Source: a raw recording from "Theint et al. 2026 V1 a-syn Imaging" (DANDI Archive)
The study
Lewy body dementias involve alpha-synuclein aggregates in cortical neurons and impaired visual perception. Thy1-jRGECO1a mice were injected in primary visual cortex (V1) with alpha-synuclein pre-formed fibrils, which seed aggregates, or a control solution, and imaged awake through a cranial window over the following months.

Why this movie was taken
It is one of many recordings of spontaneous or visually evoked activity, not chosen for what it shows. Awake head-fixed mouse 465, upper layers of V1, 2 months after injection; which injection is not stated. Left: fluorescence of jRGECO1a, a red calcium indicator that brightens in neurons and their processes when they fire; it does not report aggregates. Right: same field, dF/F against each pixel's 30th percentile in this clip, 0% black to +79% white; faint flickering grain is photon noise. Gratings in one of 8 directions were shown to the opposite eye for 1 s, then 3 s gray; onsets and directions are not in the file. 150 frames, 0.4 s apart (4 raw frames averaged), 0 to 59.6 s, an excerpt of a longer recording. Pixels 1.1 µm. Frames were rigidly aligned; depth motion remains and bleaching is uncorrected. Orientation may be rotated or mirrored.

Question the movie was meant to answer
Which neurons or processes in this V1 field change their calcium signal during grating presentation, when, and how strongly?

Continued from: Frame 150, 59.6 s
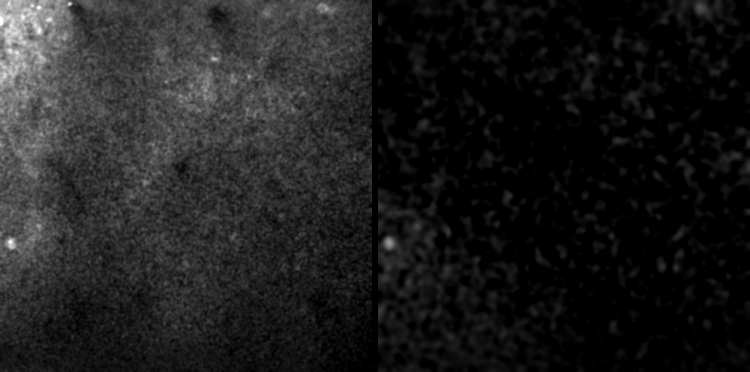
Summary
In this awake V1 network, neurons fire in brief, staggered bursts. Thy1-jRGECO1a signal can halve within 0.2 s [PMC6181368], so transients lasting a second or more imply continued spiking, while neuropil pools signal from many axons and dendrites. Little activity was detectable at 0.0 s, around 10.4 to 12.8 s and through most of 14.4 to 19.6 s. Small, changing sets of neurons took turns, with single cells at 6.4 and 14.8 s and scattered groups at 9.2, 20.4, 25.2, 32.8 and 39.2 s. At 35.2 s several separate somata were strongly raised together. By 40.0 s two cells dominated: one inside the bright corner and one in the upper middle. The lower edge cell fired in about 14 clear bouts, first at 1.2 s; nine of them came after 41 s.

Neuropil rose and fell across the field repeatedly, and its mean dF/F was roughly twice as high in the second half of the clip, with its largest rises at 35.6 and 39.2 s. A change in arousal could do this; slow drift in depth is also possible. Fluctuations of similar size occur in a recording of the same mouse in front of a black screen a month later, so they need no grating. Vessels and somata stayed in place laterally, and structure did not change more at large field-wide drops than at small ones, but small focus shifts would escape this test. The cell-specific transients are best explained by spiking.

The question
The movie answers this partly. It shows which somata changed, when, and roughly how strongly, but not whether gratings drove them. Strong examples, near or at the +79% display ceiling, are the upper-edge, bright-corner and upper-middle somata at 35.2 s, two cells at 40.0 s, two upper-middle cells at 44.4 s, the upper-edge ring cell at 45.2 s, and the lower edge cell at 22.8, 49.2, 52.0 and 58.4 s. Cells at the ceiling may have risen further. Neuropil changes were weaker, up to about 19% across the field, and broader; individual processes could not be resolved with confidence.

Four other grating recordings, including one of this mouse a month earlier, show a clear 4 s modulation of the field, and the black-screen recording shows none. Here the same analysis finds only a weak one: fluorescence is about 3% above average 1.2 to 1.6 s into each 4 s, at the limit of chance, and 3.2 and 6 s spacings fit at least as well. Shared visual drive was therefore weak or masked by ongoing activity. Direction preference and any alpha-synuclein effect cannot be judged.

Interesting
1. The lower edge cell fired in many bouts, and 8 of 14 began 1.2 to 1.6 s into the 4 s cycle, where the field also tends to peak. It could be a broadly tuned, grating-driven cell, but this timing is near the limit of chance and bouts also occur off it; arousal or high excitability remain alternatives. Repeated firing is fairly certain; the cause is not. Aligning the full recording to grating onsets, running and pupil size would separate these, and comparing many cells between injection groups would test for hyperexcitability.

2. One upper-middle soma fired with changing partners: with a neighbour about 55 µm away at 26.8 s, and just before a different one, about 35 µm away, at 35.6 s. The 26.8 s partner fired at 44.4 s with yet another cell. Neighbours here probably share only part of their input. The identities are fairly secure, the interpretation is not. Many trials per direction would test whether the groupings follow tuning.

3. Somata sometimes fired strongly while neuropil was nearly silent, as at 24.4 and 52.0 s, and the lower edge cell's signal showed almost no correlation with the field. Its drive may be sparse or cell-specific rather than shared. The dissociation is moderately certain, because depth motion could lower neuropil. Imaging with a calcium-insensitive second fluorophore, alongside axonal indicators, could test it.

